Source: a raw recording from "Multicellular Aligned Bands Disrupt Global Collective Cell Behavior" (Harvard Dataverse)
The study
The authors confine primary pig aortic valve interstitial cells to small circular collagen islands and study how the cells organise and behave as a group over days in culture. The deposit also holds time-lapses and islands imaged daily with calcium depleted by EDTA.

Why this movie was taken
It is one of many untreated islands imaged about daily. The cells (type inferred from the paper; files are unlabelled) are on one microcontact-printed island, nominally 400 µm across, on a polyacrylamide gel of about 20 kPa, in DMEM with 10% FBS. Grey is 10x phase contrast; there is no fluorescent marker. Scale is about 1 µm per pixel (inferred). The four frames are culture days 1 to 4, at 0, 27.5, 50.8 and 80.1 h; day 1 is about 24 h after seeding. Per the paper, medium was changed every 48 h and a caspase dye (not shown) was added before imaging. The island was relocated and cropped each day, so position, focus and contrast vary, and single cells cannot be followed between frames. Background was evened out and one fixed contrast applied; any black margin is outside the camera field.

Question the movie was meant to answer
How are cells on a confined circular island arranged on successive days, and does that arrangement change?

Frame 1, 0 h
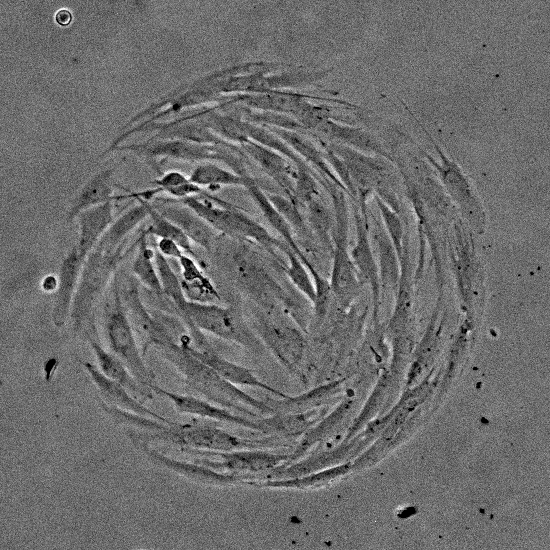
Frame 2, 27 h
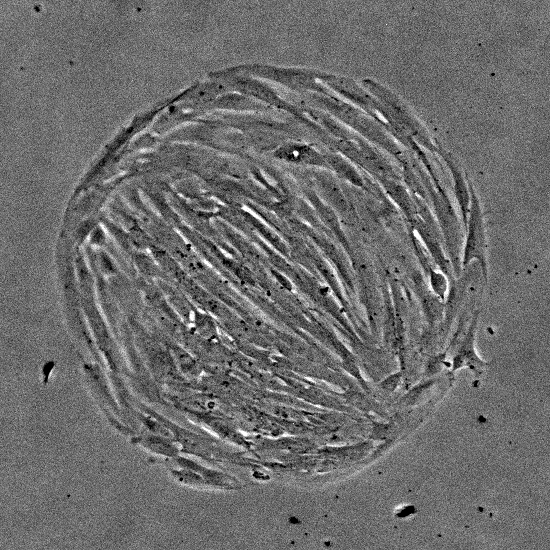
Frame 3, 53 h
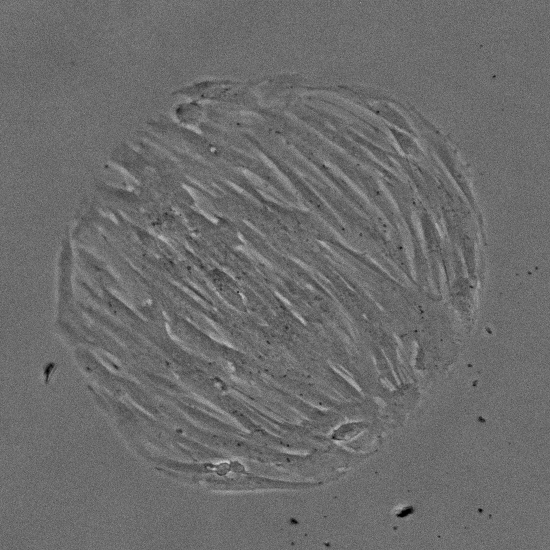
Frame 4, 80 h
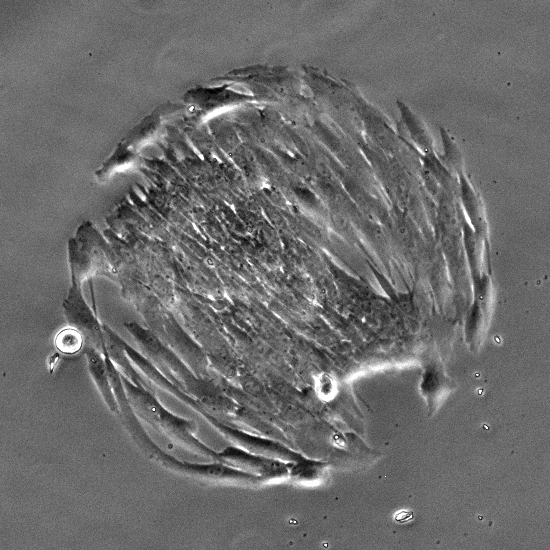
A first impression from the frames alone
The larger opening retracts to about where a +1/2-like defect lay two days earlier. Seen: on day 2 the spindle cells fan together at a point well inside the lower-right border. They still converge near there on day 3. On day 4 the inner edge of the lower-right notch lies close to that point. The left defect was nearer the border on day 2, and the opening nearest to it is the shallower one, slightly displaced along the rim. Known: theory and other cell layers show stress concentrating at half-integer defects. Inference: the defect may set how deep the sheet fails as well as where it starts, so a defect further inside gives a deeper notch. This goes beyond the notes' claim that axis direction predicts the sites. One island and two defects cannot establish it.

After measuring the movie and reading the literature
Gap opens at old alignment defect; depth unrelated
On four round islands of valve cells, gaps opened at 7 of 8 ends of the shared cell axis, where cell alignment had been singular a day or two earlier, but how deep each gap went did not follow how far inside that singular point lay.

What could not be tested comes first: whether the defect or merely the axis chooses the site, whether the gap edge was still moving, and what force opens it. These need dense time-lapse or islands where defect and axis part company.

Pig valve interstitial cells on a round island begin as a ring of border-following cells around a core and within a day or two share one axis. Where core meets rim, geometry calls for two +1/2 alignment defects, one near each axis end. The first reader proposed that the defect lying further inside set how deep the sheet later opened.

The defects are real. A winding-number map finds exactly two on day 2, at 0.70-0.76 and 0.90-0.92 of the island radius whatever the smoothing. Both ends are notched by day 4, the lower right more deeply. Registration on debris reveals a 2 degree rotation; the lower-right edge then lies 14-33 px inward of the old defect along the axis, about a tenth of the radius. That is near, but not a stop at the defect. The match also depends on the day: the defect lay at about 0.42 R on day 1 and 0.90 R or undetected on day 3.

Across four islands, gaps appear at 7 of 8 axis ends bearing a day-2 defect. Depth does not follow the defect. On the defect's own ray four gaps run clearly deeper, one by about 0.09 R, and two shallow ones coincide with it within reading error. Island 23's innermost defect has no gap on its last frame while its shallower partner does. Rank correlation is -0.30 (p=0.47) on the ray and -0.08 (p=0.84) at the apex; among the seven open gaps it is +0.05 and +0.38, neither distinguishable from zero. Eight defects can exclude a strict rule, not a moderate link. Island 26-2 is aligned only by island centre.

I read the edge as a front caught in passing: island 29-2, notched on day 3, had collapsed by day 4. Continued retraction is inferred. An attractive simpler idea, that the cap outside the defect goes first, is contradicted at one of seven gaps, where a rim cell still bridges the opening at the defect's position.

Cropping, halos or contrast did not create the gaps, which are bare gel, but daily sampling can make a moving edge look like a stop. The nearest opened work is a model tying +1/2 defects to holes in epithelial sheets (PMC13469578); fibroblast sheets contracting along their alignment on release are also known (PMC13274700). The source paper could not be opened, so it may already describe these gaps.

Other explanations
1. Defect radius sets gap depth (first reader). For: main has the right order, and 2 of 7 gap edges coincide with the defect. Against: island 23's innermost defect (0.41 R from the rim) has no gap while its partner at 0.27 R has one; no rank correlation over 8 defects. Its day-4 frame is missing, so late opening is possible. About 8%.
2. Axis direction alone sets the site and the defect is its geometric companion. For: an aligned core inside a circumferential rim requires two +1/2 defects near the axis ends. Day-2 axes 138, 38, 13, 103 degrees lie 1-27 degrees from the defects, so they cannot be separated here. About 60%, overlapping the best explanation.
3. Choice of frame or chance gives main's lower-right near-match. For: the defect moved from about 0.42 R to 0.73 R to 0.90 R or undetected. About 60%, compatible with the best explanation.
4. The cap outside the defect is lost first, so the defect gives a minimum depth. For: the defect point is in bare gel in 4 of 7 gaps. Against: at 29-2 bottom a rim cell still spans the gap outside, and the defect position lies on it; at 26-2 UR the edge on the ray is if anything outside the defect. About 12%.
5. Artefact. Registration, halo, cropping and contrast scaling do not create the notches, which are bare gel in raw-scale frames. Not correcting the 2 degree rotation does make main's match look closer. Daily sampling hides where the edge paused, so a snapshot can mimic a stop.
6. Medium change or handling tears a weak edge: not testable here.

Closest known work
PMC13469578 (opened, passages) is nearest: a model in which +1/2 defect pairs moving apart concentrate strain and start holes in epithelial monolayers. Same: defects tied to failure sites. Different: simulation, interior holes, no confined spindle cells, no gap depth.
PMC13274700 (opened, passages): fibroblast sheets detach from their edges and contract most along the alignment. Same: retraction along the axis. Different: release mostly by scalpel on millimetre PDMS slabs; no half-integer defects on islands in the passages read.
Sonam et al. 2023, PMC7614076 (tried, not open; known only as described in PMC13469578): defects before holes in tissue on soft substrates.
PMC8767198 (abstract only): defect positions for spindle cells in a disc and other shapes; no detachment.
PMC10019763 (abstract only): contractile myoblast nematic with +1/2 defects and bilayering, not rupture.
PMC10778193 (opened by word search): same group, spheroids; nothing on islands in the hits.
Left as new: only that rim gaps on these confined islands open at defect-bearing axis ends (7 of 8), with no depth rule.

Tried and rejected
Automatic particle matching with free rotation failed; replaced by hand-listed particles. Translation-only registration missed the 2 degree rotation. Texture segmentation and ray-wise edge finding were unstable in haloed or noisy frames and are not used for gap depths. My first depth table mixed on-ray and apex values (Spearman -0.19 and +0.21); it is replaced by consistent readings. My first claim that all seven gaps reach the defect depth, with the outer cap lost first, did not survive the zoomed maps and is dropped. Defect against axis as predictors could not be tested because they nearly coincide.

